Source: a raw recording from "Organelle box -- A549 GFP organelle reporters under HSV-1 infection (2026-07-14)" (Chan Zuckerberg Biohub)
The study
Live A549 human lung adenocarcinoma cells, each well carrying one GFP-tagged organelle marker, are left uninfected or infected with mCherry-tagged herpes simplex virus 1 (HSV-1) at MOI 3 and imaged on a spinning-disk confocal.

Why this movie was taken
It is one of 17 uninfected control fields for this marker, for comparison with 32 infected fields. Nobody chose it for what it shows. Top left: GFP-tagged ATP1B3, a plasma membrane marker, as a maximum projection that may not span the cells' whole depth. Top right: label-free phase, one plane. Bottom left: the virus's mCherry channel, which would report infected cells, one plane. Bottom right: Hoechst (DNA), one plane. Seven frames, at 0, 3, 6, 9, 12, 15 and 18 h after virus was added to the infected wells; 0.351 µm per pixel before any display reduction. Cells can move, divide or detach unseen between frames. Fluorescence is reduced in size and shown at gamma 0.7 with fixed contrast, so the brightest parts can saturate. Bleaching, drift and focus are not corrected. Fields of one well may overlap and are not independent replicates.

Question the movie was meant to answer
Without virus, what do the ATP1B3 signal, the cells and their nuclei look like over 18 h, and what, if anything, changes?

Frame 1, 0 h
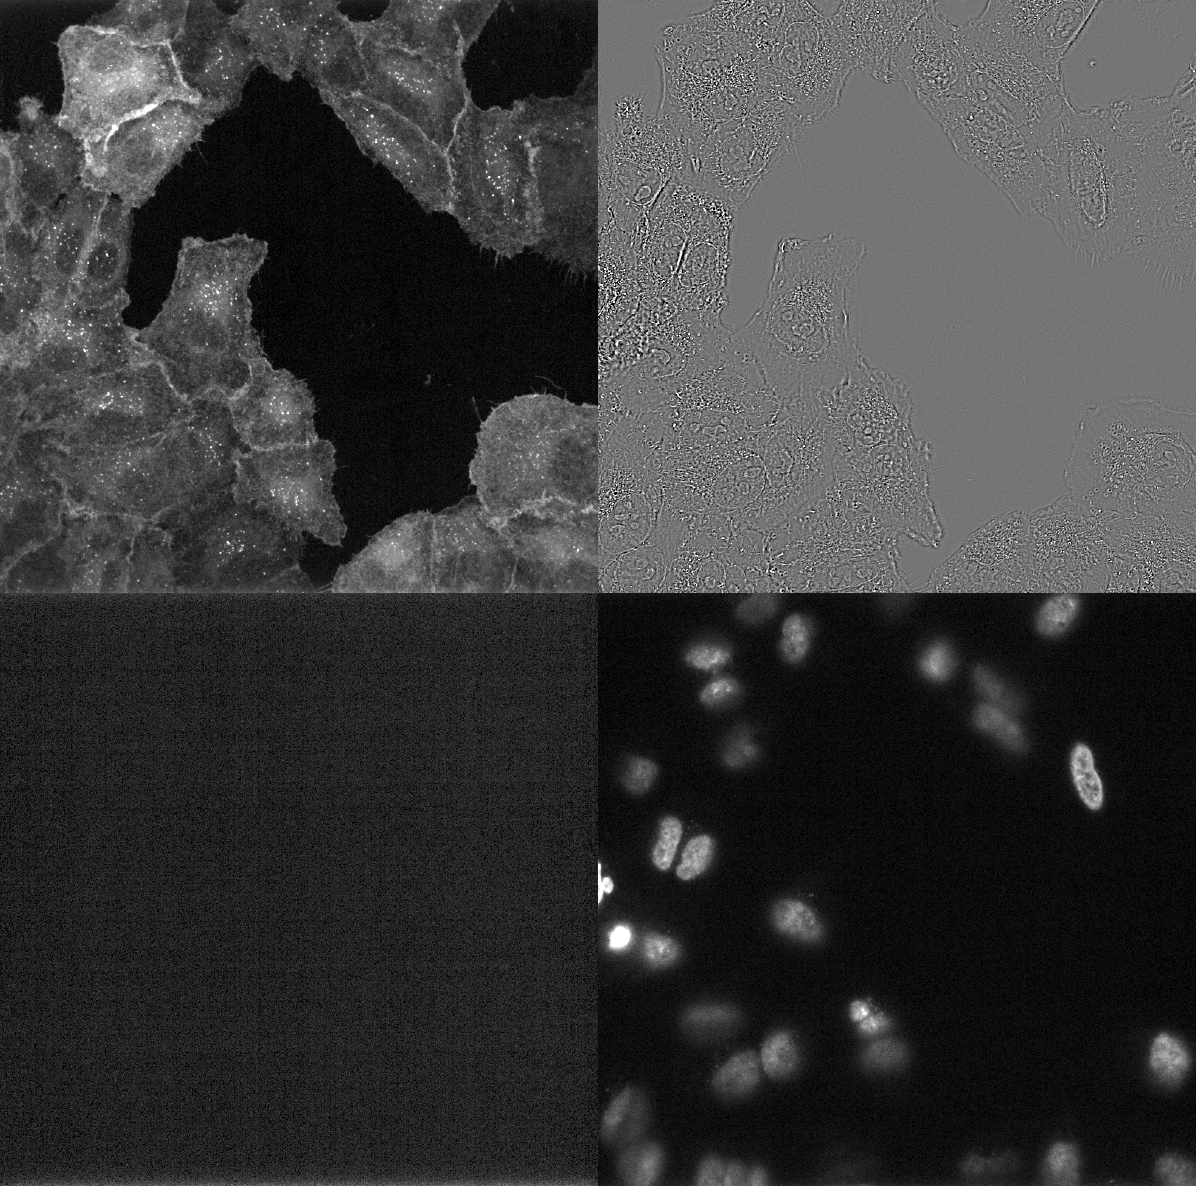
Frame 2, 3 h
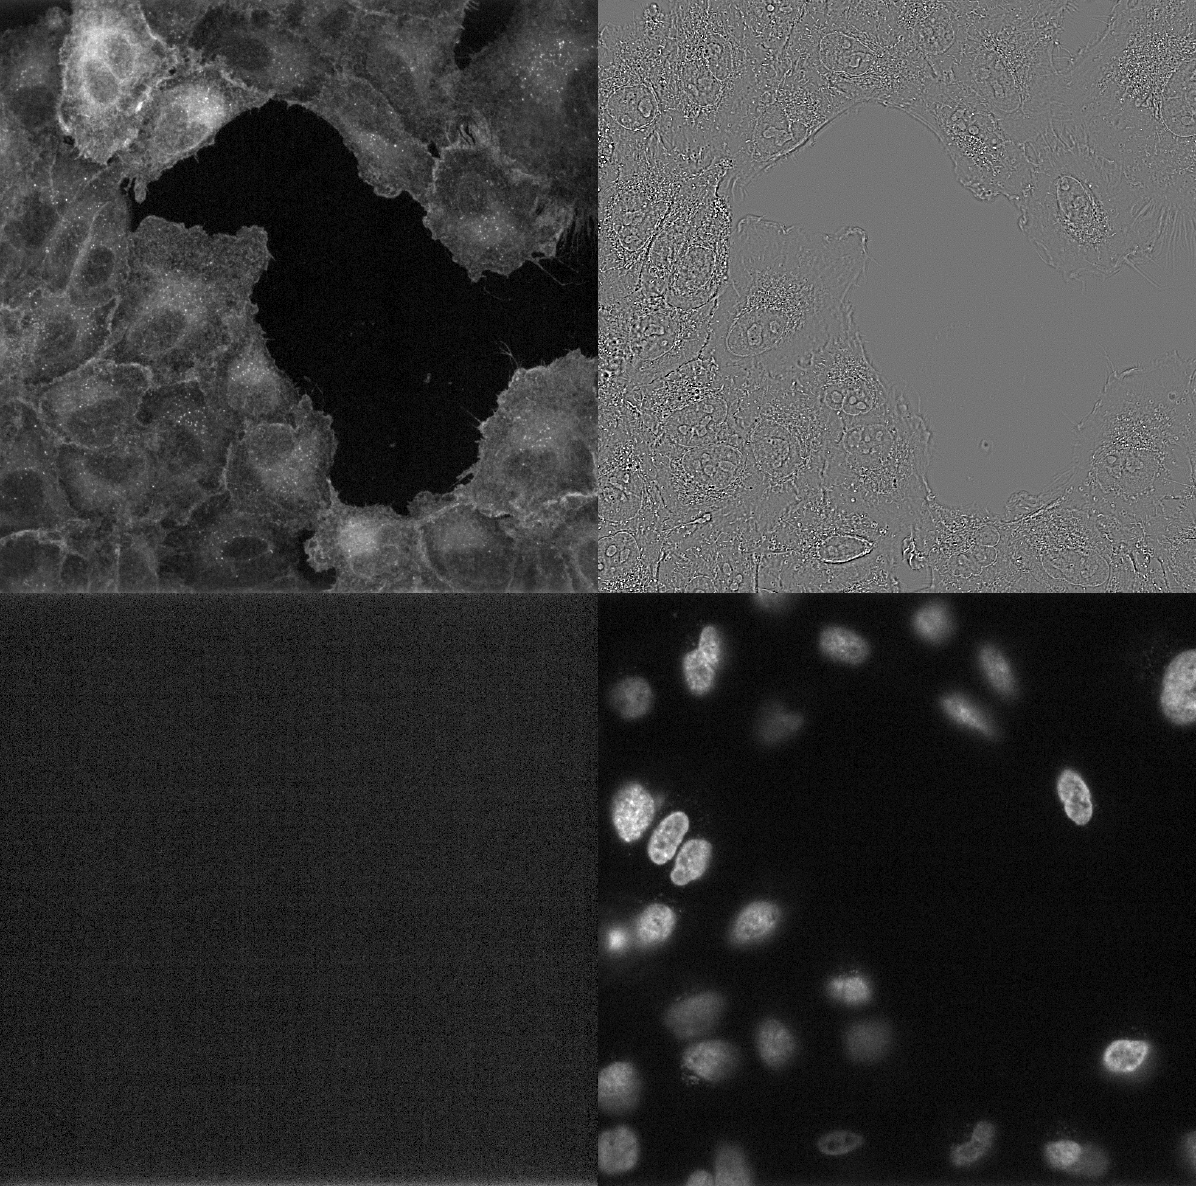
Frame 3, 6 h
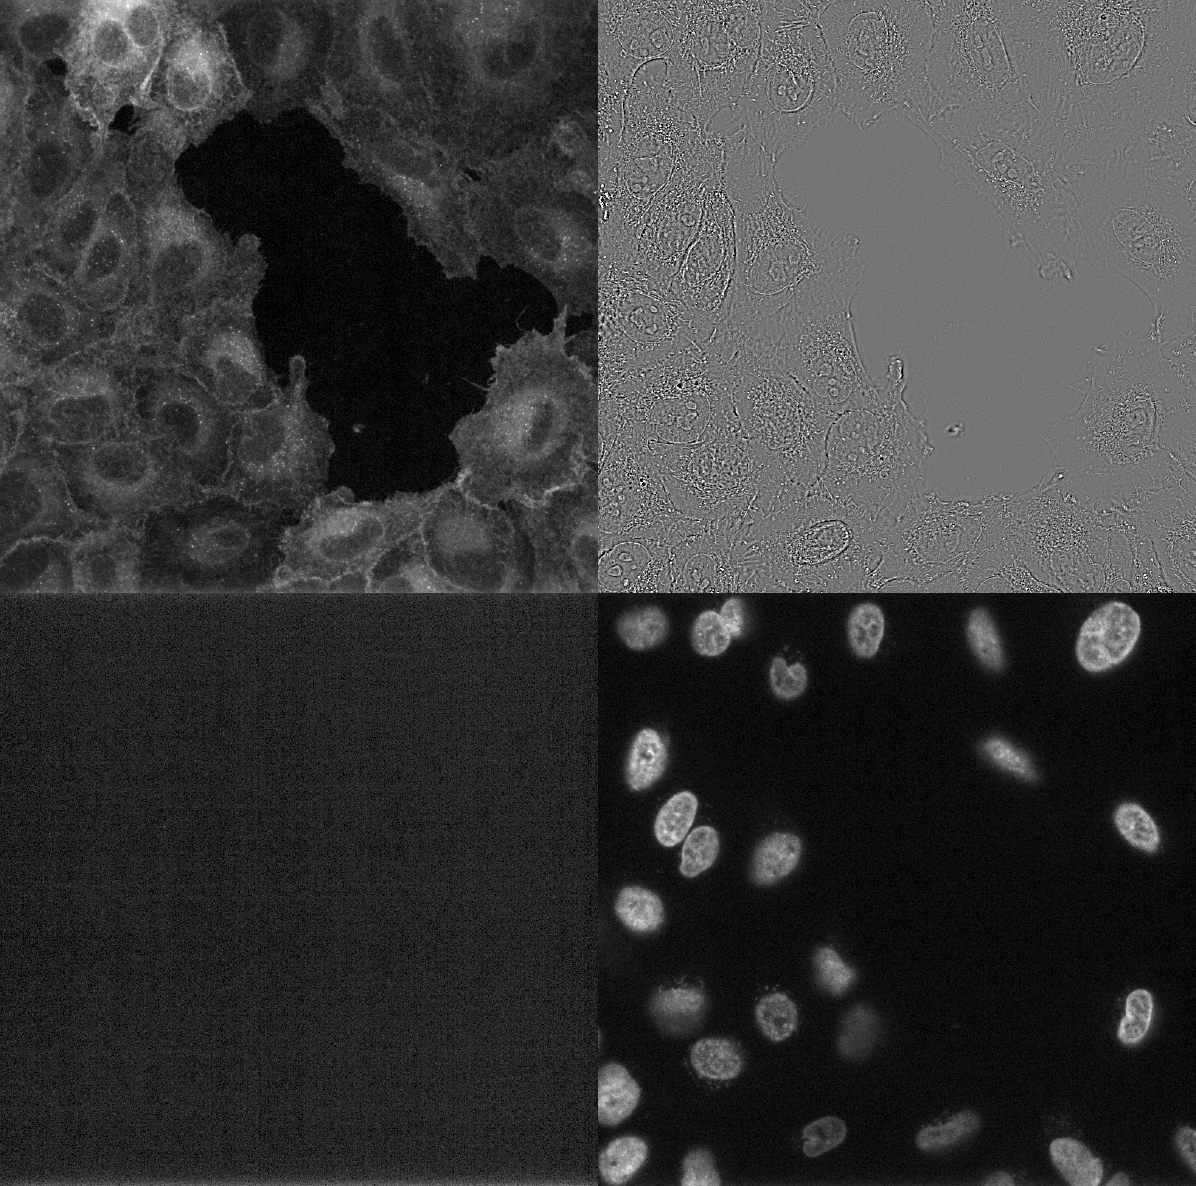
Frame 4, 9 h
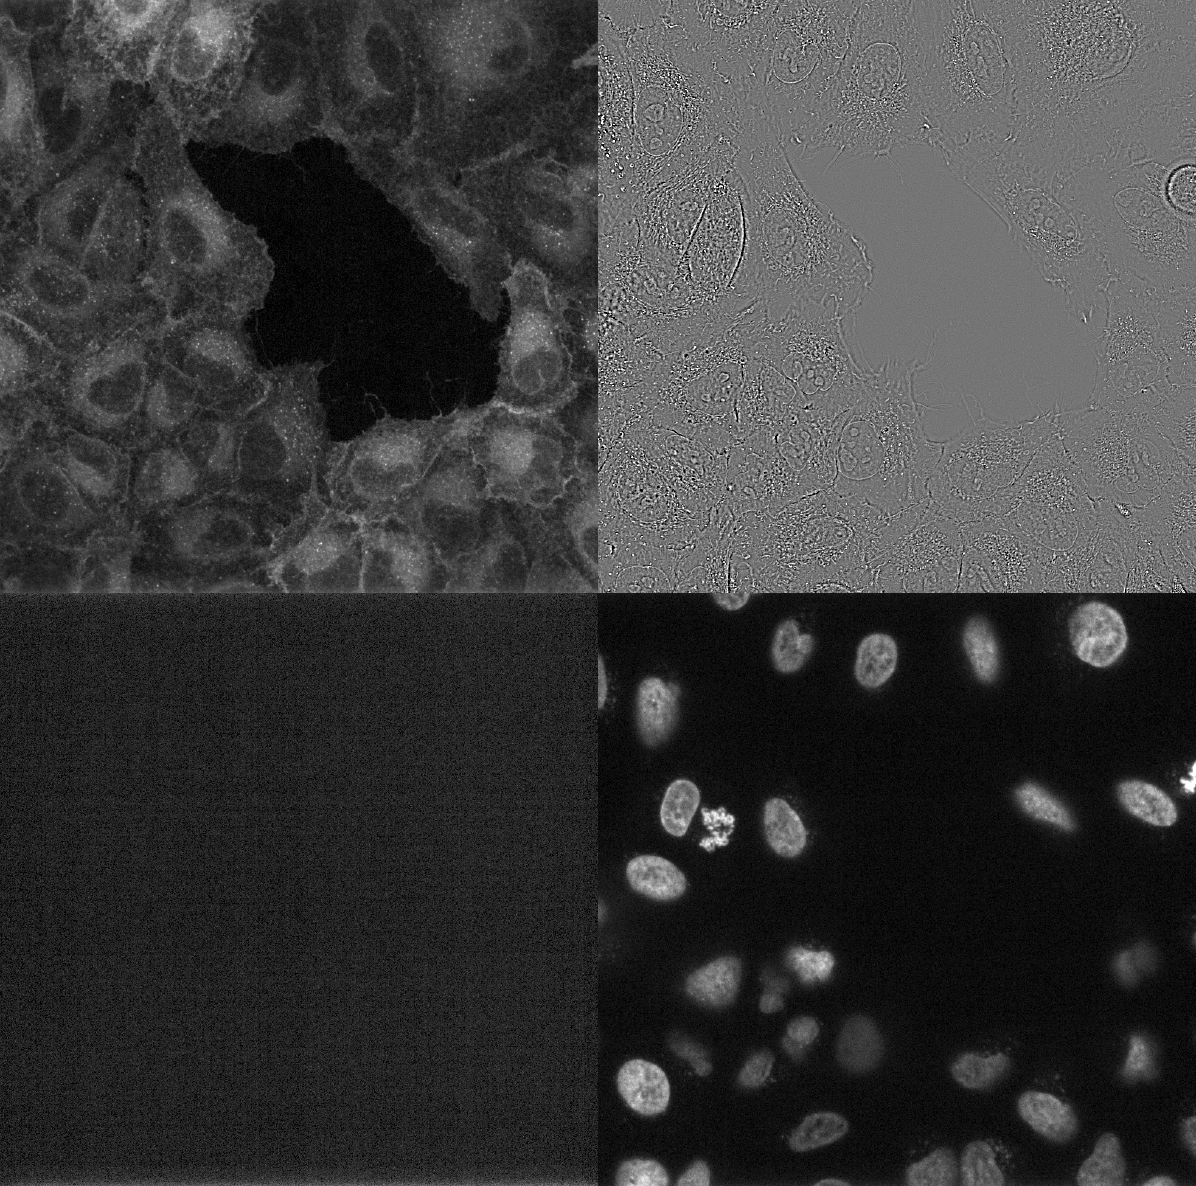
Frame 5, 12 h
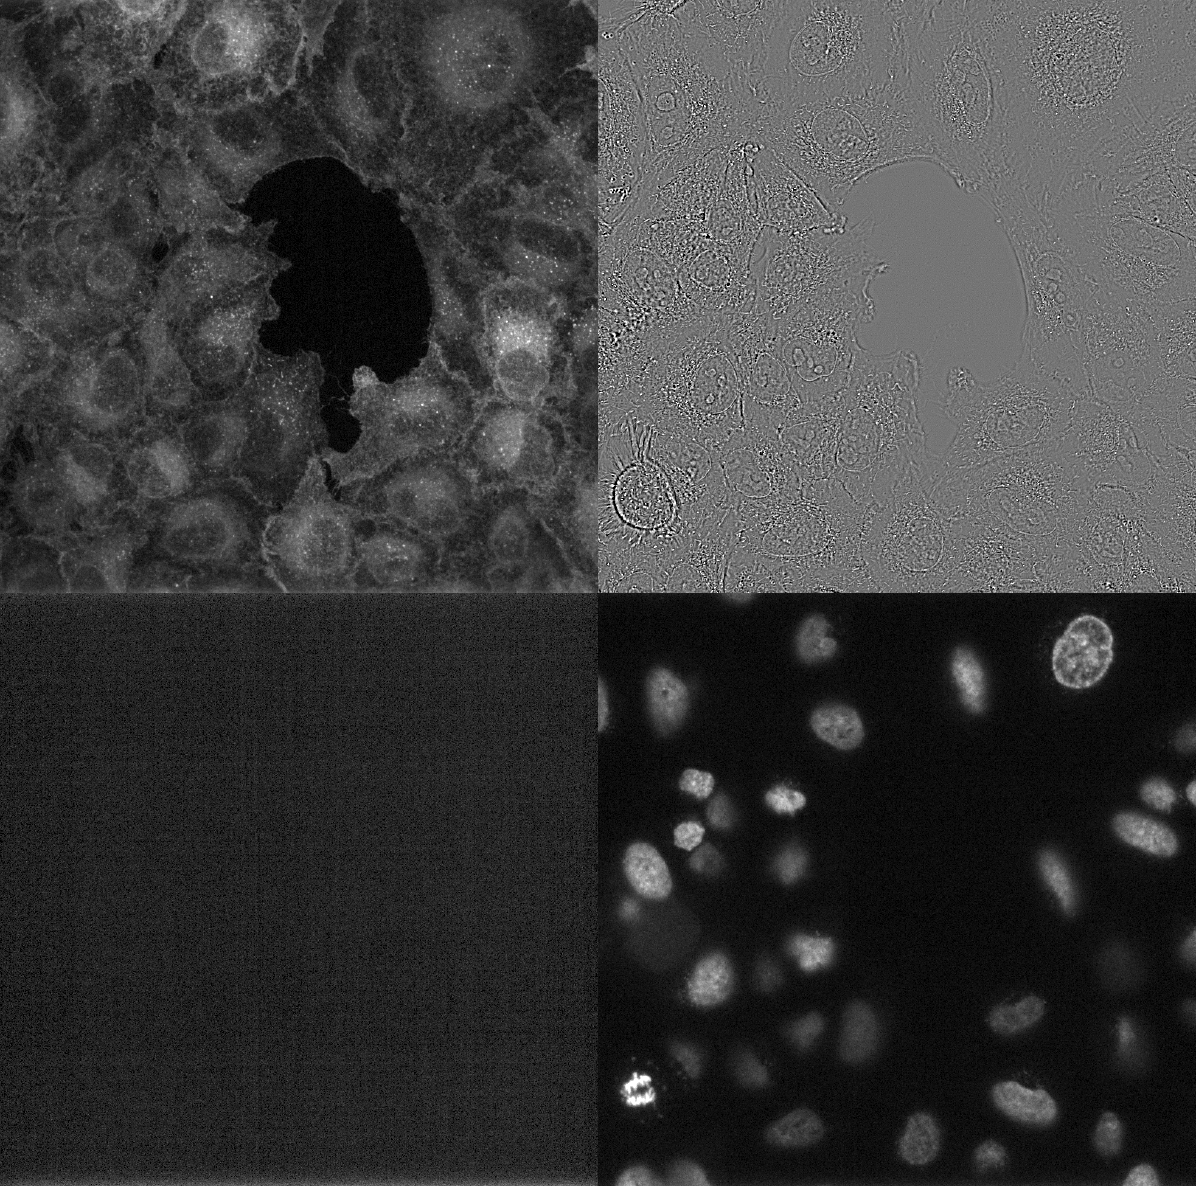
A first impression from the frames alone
ATP1B3 fades at contacts and in puncta over the first 6 h, then holds steady. Seen: contacts and small puncta are clear at 0 h. Fewer than half of the bright puncta remain at 3 h, average brightness is down by about a third at 6 h, and the level then plateaus while cells keep dividing and crowding. Known: the β subunit travels with the α subunit, and the pump's surface amount changes with endocytosis, ionic conditions and adhesion. Inference: an early disturbance (medium change, dye addition, settling) followed by a new steady state fits better than steady bleaching, which should continue. The notes report the same early fading in two other uninfected fields. A marker that moves this much without virus could be mistaken for a viral effect early in infection. A changed projection depth remains possible.

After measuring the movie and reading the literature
Uninfected cells' membrane marker dims early, then slows
In four of four filmed fields of never-infected cells, the glow of a tagged membrane protein fell by about a fifth to a third in matched cells during the first six hours and then changed much less, but the images cannot show whether the cells or the imaging cause it.

The cause of this fading cannot be settled here: full stacks, exposure logs and a second GFP marker are missing. What follows separates what is seen from what is inferred.

ATP1B3 is a beta subunit of the sodium pump, so its GFP signal should mark the cell surface and the vesicles that carry it. In this uninfected A549 field, mean brightness drops from 50.1 at 0 h to 34.5 at 6 h and then stays between 33.7 and 36.6. Cells matched by their nuclei give the same steps, 0.83 and 0.81. All six fields opened, four control and two virus, fade in both early steps. The controls lose 21 to 33% in matched cells by 6 h. The fall slows rather than stops: all four controls are still slightly below 1 at 6-9 h.

Three parts of the first description need trimming. Contacts in the main field fade exactly as the rest of the cell does (0.67 and 0.67), though slightly more than the rest in the other three controls. 'Fewer than half of puncta at 3 h' depends on the cutoff, 51% or 82%, and dimming alone can halve such a count. And per detected nucleus, signal keeps falling as cells crowd.

Some puncta loss is left over. Brightness-relative counts are 27-55% lower at 6 h in four of four controls. Dimming frame 1 and blurring it to the measured punctum width leaves the loss unexplained in three controls and nearly explains A6_1. In two of two virus wells the count rises. Bleaching under one protocol would not predict that contrast; nor would a shared handling disturbance.

I put imaging effects, bleaching balanced by new protein plus focus or projected depth, at about 45%; settling after handling at 35%; dilution by spreading at 12%; focus alone at 8%. The plateau does not exclude bleaching. Against bleaching, the second drop is as large as the first in the main field and B6_7. Against a shared disturbance, two fields of one well differ, -31% and -9% in mean. A maximum projection that misses part of the cell could have produced part of the effect, but nuclear shadows give no positive sign of it.

The record has no paper. The nearest opened work shows pump beta leaving the surface of alveolar cells, A549 included, over hours in high CO2 (PMC8283768); only an untreated ATP1B3 time course is left as new. The practical message: in these fields, early ATP1B3 dimming needs matched controls before it is credited to virus.

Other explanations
1. Biological settling after handling (the first reader's cause), about 35%. For: puncta loss beyond dimming plus blur in 3 of 4 controls; slight extra contact loss in 3 of 4. Against: fields of one well differ (matched 6 h product 0.67 in main, 0.79 in B6_7; field mean -31% and -9%); A6_1 puncta rose at 3 h and its 6 h loss is nearly explained by blur; puncta rose in 2 of 2 virus wells, which were presumably handled alike; handling is undocumented.

2. Spreading and dilution as main cause, about 12%; likely contributor. For: main covered area 68 to 80% by 6 h, summed signal -18% against mean -31%; B6_7 summed signal rises 9.98M to 11.82M. Against: summed signal still falls in main (-18%), A6_4 (-19%) and slightly in A6_1 (-5%); cells cross the frame edge.

3. Focus or projection depth alone, about 8%. For: several Hoechst nuclei blurred at 0 h and sharper by 6 h; small puncta broadening. Against: all 6 fields change in the same direction; no consistent nuclear-shadow trend (A6_1 0.83, 0.61, 0.76; A6_4 0.69, 0.75, 0.68).

4. Virus: cannot explain the controls (mCherry panel 13.8-15.8 throughout); may deepen the 3-6 h step in virus wells.

5. Display clipping: excluded (at most 0.13% in the fields printed).

6. Hoechst-loaded vesicles bleeding through: no support, but no positive control.

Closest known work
Nearest opened: PMC8283768 (passages). Na,K-ATPase beta in A549 and other alveolar cells leaves the surface and is degraded within hours in high CO2, more slowly in normal CO2. Same: cell line, pump beta subunit, hours. Differs: the construct is beta1, stimulus imposed, biochemical assay. What is left as new: only an untreated ATP1B3-GFP time course, cause unknown.
PMC11254989 (opened, passages): review of pump internalisation and recycling under stimuli. Differs: no untreated time course in the passages read.
PMC7073107 (abstract only): high CO2 retains the beta subunit in the ER and lowers the surface complex.
PMC3528736 (abstract only): vitamins in common media greatly speed GFP bleaching in live cells; not this marker.
No report of ATP1B3-GFP fading in untreated cells was found.

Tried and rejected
- Saturation: negligible.
- Uniform dimming as full account of puncta loss: explains the fixed-cutoff halving, not the relative loss.
- Blur as full account: an arbitrary 0.6 px blur brings main's count much closer, but blur matched to measured width with noise restored does not, in 3 of 4 controls; nearly enough in A6_1.
- Contact-specific loss: absent in main, slight in 3 of 4 controls.
- Nuclear shadow as a depth test: no consistent trend, not decisive.
- Hoechst overlap with GFP puncta: none, no positive control.
- First ridge script failed on a library argument and was rerun.
- Not runnable: full stacks, other GFP markers, exposure count, the 13 control fields not available here.

